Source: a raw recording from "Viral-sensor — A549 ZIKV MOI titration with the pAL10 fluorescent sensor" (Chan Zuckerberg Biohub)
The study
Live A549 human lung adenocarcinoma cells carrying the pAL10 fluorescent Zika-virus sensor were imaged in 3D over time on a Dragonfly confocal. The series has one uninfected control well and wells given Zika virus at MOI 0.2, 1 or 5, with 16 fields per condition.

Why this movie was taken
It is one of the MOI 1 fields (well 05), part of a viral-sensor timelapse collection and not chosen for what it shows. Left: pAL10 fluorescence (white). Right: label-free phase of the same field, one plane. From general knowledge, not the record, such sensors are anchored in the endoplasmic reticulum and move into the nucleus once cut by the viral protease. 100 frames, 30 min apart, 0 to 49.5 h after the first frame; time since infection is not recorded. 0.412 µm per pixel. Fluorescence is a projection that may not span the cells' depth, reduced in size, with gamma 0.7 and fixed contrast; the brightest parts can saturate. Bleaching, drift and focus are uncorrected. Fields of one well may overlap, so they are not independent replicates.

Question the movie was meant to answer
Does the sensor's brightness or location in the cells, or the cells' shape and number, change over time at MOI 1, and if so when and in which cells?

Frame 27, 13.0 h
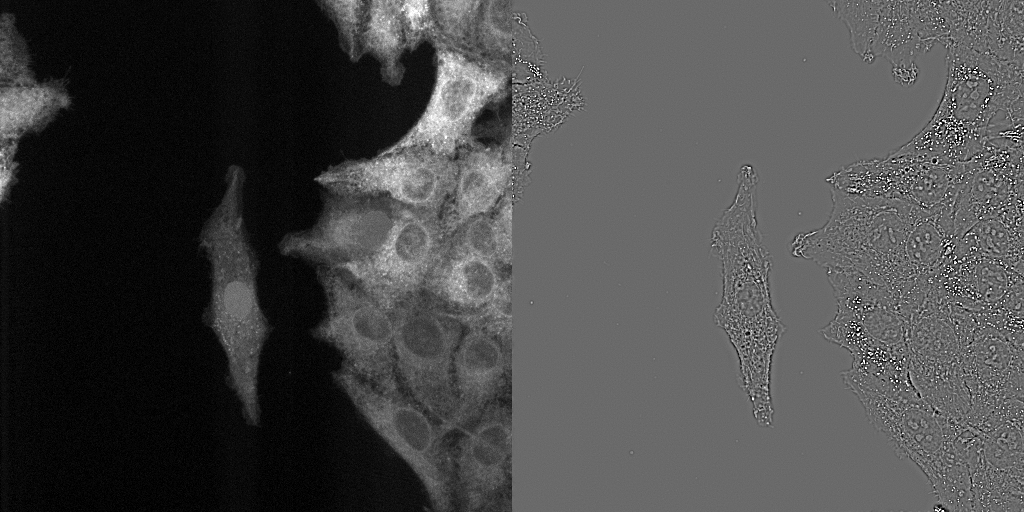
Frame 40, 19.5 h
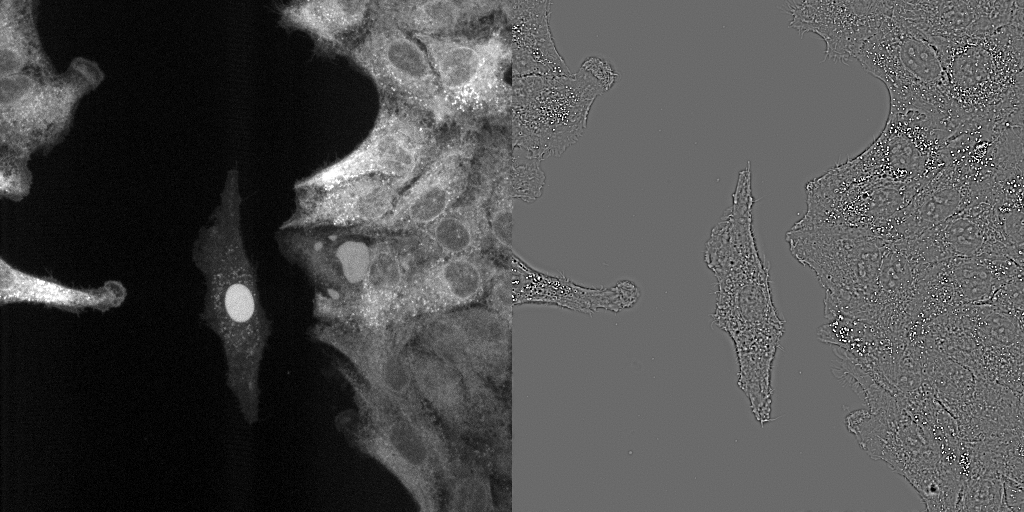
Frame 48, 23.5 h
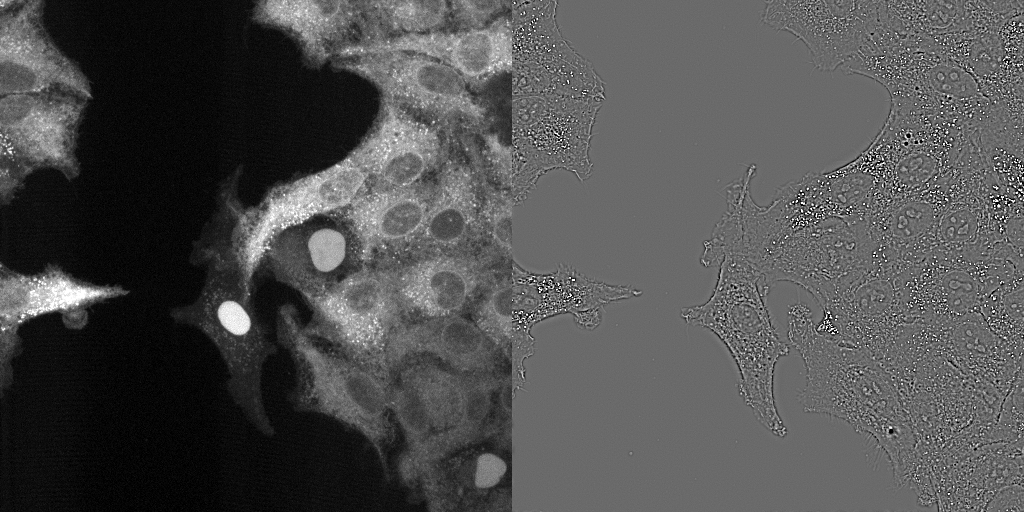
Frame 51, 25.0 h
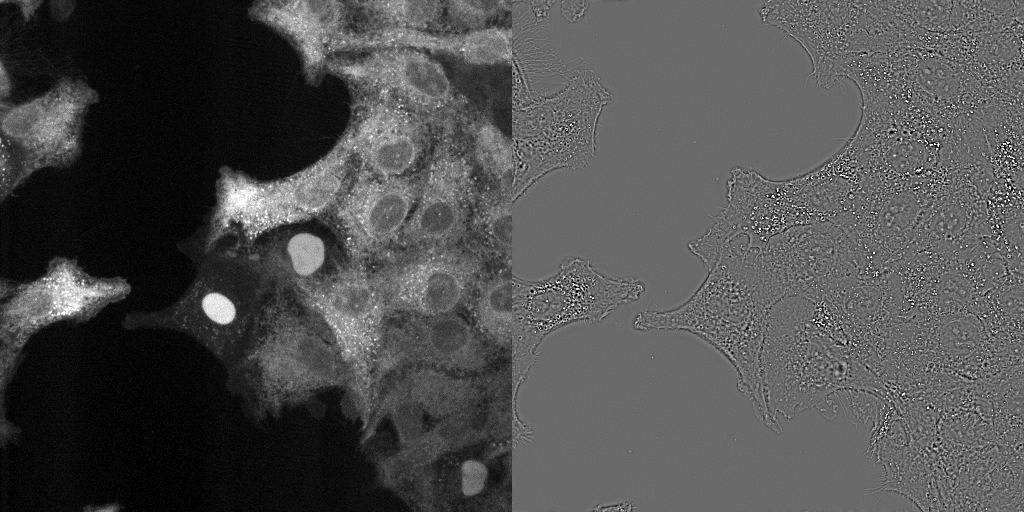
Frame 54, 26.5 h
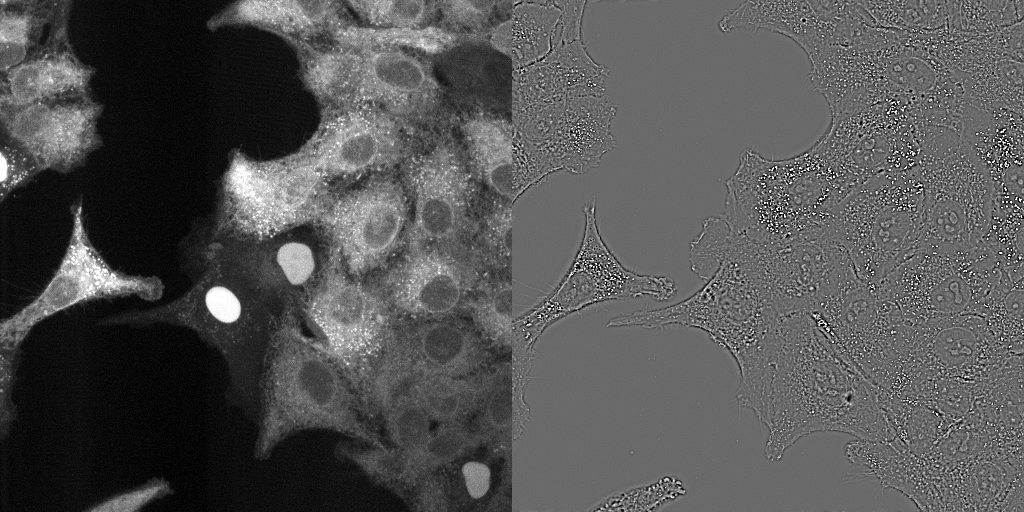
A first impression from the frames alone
Sharp-edged, sensor-rich bodies appear during cleavage, outshine the nucleus, then vanish as the nucleus rounds and brightens. Frames: several smooth, even bodies appear from 14.5 h, are brighter than the nucleus at 15.5-16.5 h, shift and persist to 19.5 h, and are gone by 21 h. Over that time the nucleus becomes brighter and rounder. No equivalent is seen in the other converted cells. Inference: the fragment may concentrate in non-nuclear compartments before reaching the nucleus, as condensates, micronuclei or pockets enclosed by remodelled ER. Their loss as the nucleus fills would fit release and import, but degradation or micronuclear rupture would also fit.

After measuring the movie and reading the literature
Bright cytoplasmic bodies come and go during sensor conversion
In 4 of about 11 converting Zika-infected cells looked at closely, one of them only faintly, a few smooth bright blobs appeared in the cytoplasm as the sensor moved into the nucleus and then faded; what they are was not tested, though clumps of virus-remodelled endoplasmic reticulum are the likeliest guess.

First, what is missing: no ER, DNA or viral-protein marker and no 3D stack were available, so what the bodies are, and why they fade, is untested.

Seen: in the edge cell, the nucleus is about as bright as the perinuclear cytoplasm by frames 26-28, so import has begun before any body is visible. At 14.5 h two smooth, sharp-edged bodies appear on either side of the smooth mass beside the nucleus. They grow to about 40 µm² in all, change number and shape, then fade; the last are seen at 20.0 h. They are unsaturated. In this one measured cell they outshine the nucleus early (1.3-1.6 times), match it near 18.5-19 h and end dimmer. The projection may not span the cell, so movement in depth could contribute and the ratio is not a concentration.

The claim of uniqueness holds for the cells followed in this movie but not beyond it. Over four infected movies, 4 of about 11 converting cells viewed closely had such bodies, one faintly; in the MOI 0.2 cell they start peripherally and gather at the nucleus. The other cells had fine puncta. This is an approximate, hand-picked count.

Against a link to infection: an automatic detector did not separate infected from uninfected fields by rate, and one uninfected field held a single smooth oval body. No group of bodies was found among the control candidates.

Against direct transfer: the nucleus gains about 48 units/h while the bodies grow, 34 while they vanish and 35 afterwards (constant nuclear area assumed). Total loss (97) is of the same order as the gain over that time (119), but there is no burst. Slow release and degradation both fit.

Inferred: the likeliest identity (about 45%) is virus-condensed ER packed with anchored sensor that is later cut. The nearest paper opened, PMC10754076, reports ER clusters in live Zika-infected HeLa cells that grow, merge and converge beside the nucleus and stain for NS2B and NS3. Its marker cannot be cut and its clusters persist; the body here also grew faster than that paper's mean, and most cells viewed had none. Organised ER or aggregates made by the sensor itself, and condensates of cut fragment, remain open. Micronuclei are unlikely: no division was seen, and the bodies arise from nothing and lack a phase outline. Papers on ER-anchored flavivirus sensors mention no such bodies in the passages read. The record has no paper.

Verdict: bodies and timing confirmed in one cell and seen in a few others; uniqueness refuted; mechanism cannot be told. What is left as new is their appearance and fading in a cleavable sensor.

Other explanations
- Sensor-driven organised smooth ER or protein aggregates, about 20%. For: smooth, even, sharp-edged; only a minority of cells; one similar body in an uninfected field; fluorescent ER-membrane fusions can do this (openings only). Against: appear during conversion in 4 cells.
- Condensates or membrane-enclosed pockets of cleaved fragment, about 17%. For: appear after import starts and brighten alongside the nucleus up to about frame 35. Against: brighter than the nucleus from the first frame; no phase counterpart. Not excluded.
- Lysosomal/autophagic bodies, about 10%. For: fine bright puncta are common in converted cells. Against: those are small, many and persistent; these are few, large and transient.
- Micronuclei, about 3%. For: smooth, nucleus-like brightness. Against: no division seen in this cell; they grow from nothing and change number and shape; no phase outline. No DNA dye, so not formally tested.
- Debris, overlying cell, or movement in and out of the projected depth, about 5%. Against: present for 12 frames, move with the cell, unsaturated, recur elsewhere. The stack was not available.

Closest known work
Nearest: PMC10754076 (opened in passages). ZIKV in HeLa with an RR-mNeonGreen ER marker. Same: bright dense ER clusters that arise at several sites, grow, merge and converge near the nucleus. Differs: non-cleavable marker, clusters persist, no protease sensor. Left as new: only that large bodies in a cleavable sensor appear and fade during conversion, in a minority of cells; their identity with those clusters is not shown.
- PMC9640912 (opened in passages): FlavER, ER-anchored GFP-NLS cut by flavivirus protease, live DENV. Same sensor principle; no such bodies in the passages returned.
- PMC12336820 (opened in passages): ER subdomain and membrane proximity determine cleavage; no such bodies in the passages returned.
- PMC7708840 (abstract opening only): ZIKV dense tubular ER matrices.
- PMC8430881, PMC2737311, PMC3618057 (openings only): organised ER or bodies with fluorescent membrane proteins.

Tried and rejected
- Checks failed on an import and were repeated as 14 and 15.
- A first blob detector counted nuclei and texture and was useless for comparing movies.
- A stricter detector recovered the target bodies but did not separate infected from uninfected fields by rate; this goes against a link to infection and is reported as such.
- Top-hat totals per box were contaminated by neighbouring cells; only positions in the main cell are used.
- Automatic nuclear segmentation leaked; its area and roundness are not used.
- A burst of nuclear gain as the bodies vanish was looked for and not found.
- The fine puncta of converted cells were considered as the same thing and rejected: smaller, more numerous, persistent.
- No complete census of converting cells was made; the tool allowance was used up.

